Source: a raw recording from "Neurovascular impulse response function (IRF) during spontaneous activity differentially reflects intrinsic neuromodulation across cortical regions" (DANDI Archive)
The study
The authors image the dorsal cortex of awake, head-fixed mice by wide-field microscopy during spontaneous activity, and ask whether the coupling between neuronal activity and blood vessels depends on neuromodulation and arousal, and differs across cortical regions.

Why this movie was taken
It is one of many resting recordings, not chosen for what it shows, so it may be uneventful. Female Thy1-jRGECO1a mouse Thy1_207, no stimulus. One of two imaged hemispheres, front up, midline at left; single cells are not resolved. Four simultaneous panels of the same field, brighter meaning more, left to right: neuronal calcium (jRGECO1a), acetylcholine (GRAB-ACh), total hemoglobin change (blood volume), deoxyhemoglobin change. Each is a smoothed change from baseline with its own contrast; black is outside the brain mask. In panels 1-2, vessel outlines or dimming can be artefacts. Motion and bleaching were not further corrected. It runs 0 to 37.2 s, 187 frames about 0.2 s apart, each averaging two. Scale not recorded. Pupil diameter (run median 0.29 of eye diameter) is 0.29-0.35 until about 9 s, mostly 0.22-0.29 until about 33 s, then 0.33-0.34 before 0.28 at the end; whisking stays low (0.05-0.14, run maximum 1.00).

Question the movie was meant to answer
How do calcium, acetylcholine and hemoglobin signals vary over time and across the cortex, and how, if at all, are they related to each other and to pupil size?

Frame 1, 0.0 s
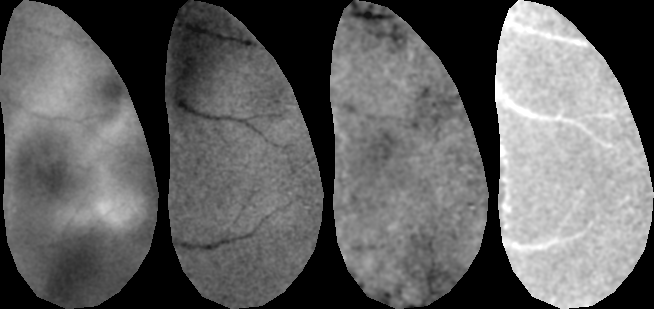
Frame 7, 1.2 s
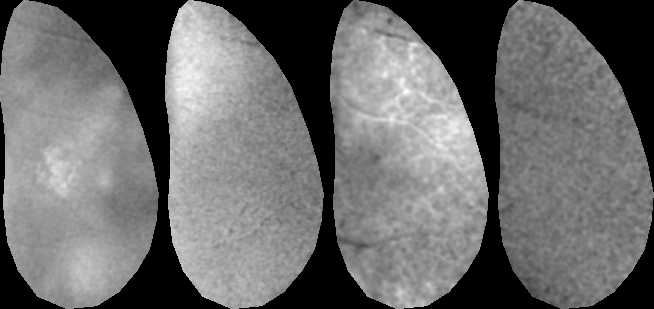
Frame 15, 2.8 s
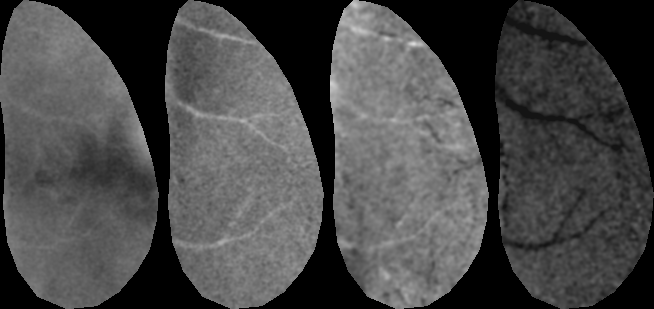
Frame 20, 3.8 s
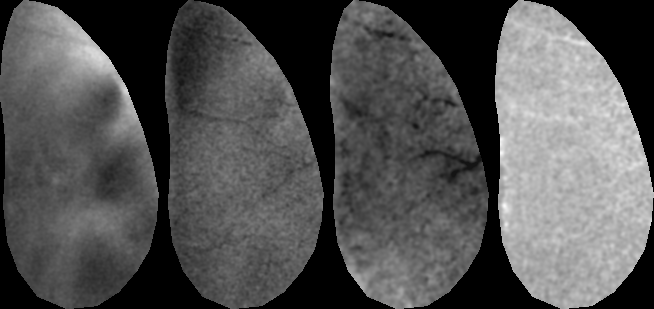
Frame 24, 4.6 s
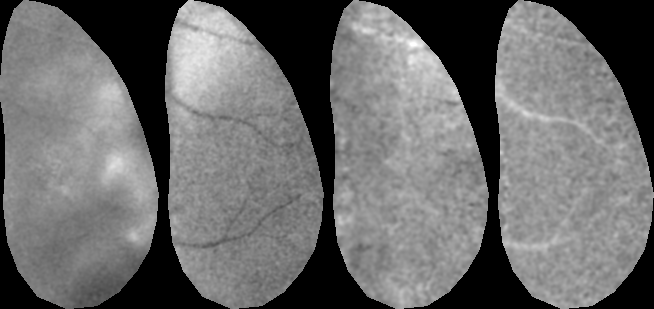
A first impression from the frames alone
Acetylcholine pulses are paired with flares of one small, distant cortical patch. Seen: acetylcholine rises anteromedially, yet its pulses come with or just after flares of a separate medial parietal patch (1.2, 4.0, 6.0-6.2, 11.6, 21.4-21.6, 28.6, 32.4, 33.8-34.0 s). My summary counted 12 of 14 pulses within 0.4 s, against about a third expected by chance. The order varies: the burst led at 21.4-21.6 s, acetylcholine led by one frame at 32.2-32.4 s, and acetylcholine also began first near 36.6-36.8 s. Inference: one event, such as a small body movement or a transition out of silence, may recruit both. If the patch is trunk or hindlimb sensory cortex, movement feedback would explain why whisking stayed low. Counterexample: the patch was still active at 22.2-22.4 s as acetylcholine drained.

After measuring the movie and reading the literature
Acetylcholine pulses accompany a broad midline cortical surge
In a quietly resting mouse, most brief rises of acetylcholine at the front of the cortex (11 of 15) came within about a fifth of a second of a burst of neuronal activity along the back midline, and the small bright patch first noticed is the loudest part of that wider burst, not a private partner.

What fails comes first. Acetylcholine pulses are not paired with one small distant patch. Averaging calcium at the abrupt rises shows a sheet of activity over the posterior midline, the patch and a posterolateral spot, with lateral cortex following about 0.4 s later. Correlation with the acetylcholine increment is highest at the midline and falls through the patch to the side (0.55, 0.38, -0.12). With the midline held constant the patch's partial correlation is -0.28, while the midline keeps +0.51. Half of the patch flares (10 of 20) bring no pulse. The midline's lead is nevertheless one of degree: counted by event, midline and patch each rise at 11 of 15 onsets, and even lateral cortex reaches 8 of 15, p=0.073.

What holds is that pulses and parietal flares go together. A flare lay within 0.4 s of 14 of 15 onsets and within 0.2 s of 11, against 54% and 35% in shifted data (p=0.006). The link survives in low-motion frames and after removal of haemoglobin signals, 9% colour leakage and clipped frames. Averaging two frames blurs order but would not make this map. The clips were taken where pupil size varies most, so such events may be over-represented.

The second movie of this mouse repeats the midline rise (16 of 16 onsets), though strict flare counting there is not significant (p 0.11). Three other mice show it at 7/7, 4/4 and 7/9 onsets; a fourth does not (3/7, p=0.40). In two of those mice midline calcium adds nothing beyond calcium under the acetylcholine field, and acetylcholine at the midline itself carries part of the link everywhere, so a midline privilege is claimed for this mouse only.

Cause is untested. A brief arousal or small movement that recruits both signals is the simplest inference: pupil is larger about 1.5 s after acetylcholine rises in both movies (r 0.60, 0.78) and whisking is marginally higher (p about 0.05). Limb feedback or a retrosplenial event remain possible; body video, EMG, hippocampal recording and atlas registration are needed and absent. At 0.2 s per frame, calcium is simultaneous or one frame early.

The nearest paper opened, from the same laboratory, reports high calcium-acetylcholine correlation at rest within one area (PMC11177117); the map across areas is what is left. Lohani et al. 2022 may already contain it but could not be opened, and the source article was not found. I class this as a new case of a known kind.

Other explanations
1) Specific pairing with one small patch (trunk/hindlimb feedback): about 10%. For: patch jump is largest, and its event count equals the midline's. Against: partial correlation is negative; flares without ACh are common. Limb feedback could still be part of the wider surge. 2) Retrosplenial event linked to hippocampal ripples or micro-arousal: about 10%. For: calcium is low before onsets; PMC9876570 reports retrosplenial changes around awake ripples with EMG tone rising after some. Against: deactivation dominated one of its signals; no hippocampal recording here. 3) Crosstalk of jRGECO1a into the 470-nm channel (3-9% in the same laboratory): under 3%; subtracting 9% leaves r 0.53. 4) Motion: under 3%. 5) Haemodynamic correction error shared by both fluorescence channels: under 5%; regressing out haemoglobin leaves r 0.53, and ACh steps do not follow haemoglobin steps in this movie (r 0.04, 0.01). In rec_16123995 and rec_16123968 they do partly (down to -0.46), so those are weaker support. AM deoxyhaemoglobin does change by about 0.9 uM around onset. 6) Chance: unlikely.

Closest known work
Nearest opened: PMC11177117 (passages), same laboratory and sensors; high calcium-ACh correlation at rest within one area. Left as new: where on the cortex calcium rises at the moment of a frontal ACh onset. PMC10661869, Lohani et al. 2022 (tried, not in the open collection; known here only from title and citations): spatially heterogeneous coordination of cholinergic and neocortical activity; probably the closest result, contents unchecked, so it may already contain this. PMC10238096 (passages opened): cholinergic axons over dorsal cortex, including retrosplenial, share an arousal/movement signal; no cortical calcium map in the passages read. PMC5105162 (passages opened): cholinergic axons lead pupil by about 0.5 s in stillness; fits the later pupil rise; imaged axons, not wide-field calcium. PMC13251989 (passages opened): ACh photometry tracks spontaneous pupil and orofacial movement; no cortical calcium map in the passages read. PMC9876570 (passages opened): retrosplenial changes around awake ripples; no ACh in the passages read.

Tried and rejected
Small-patch specificity: rejected by profile, regression and partial correlations, although event counts alone do not separate patch from midline. 'Midline decides which flares carry a pulse': dropped as a general claim; it rests on 10 vs 10 and 5 vs 5 flares in one mouse. Motion, crosstalk, haemoglobin and clipping: none removes the effect. Fixed order: unresolved at 0.2 s. Raw-level correlation (0.63-0.65) not used because both signals drift with state. Data handling: each frame averages two at 10 Hz and is lightly smoothed, which blurs order but cannot create a coupling with this map; each clip is 37 s from a run, chosen from the half with most pupil variation for movies with pupil data, so arousal events may be over-represented and rates should not be generalised. The automatic ACh field is not anteromedial in every mouse. Jump z values use correlated surrogates and few events.

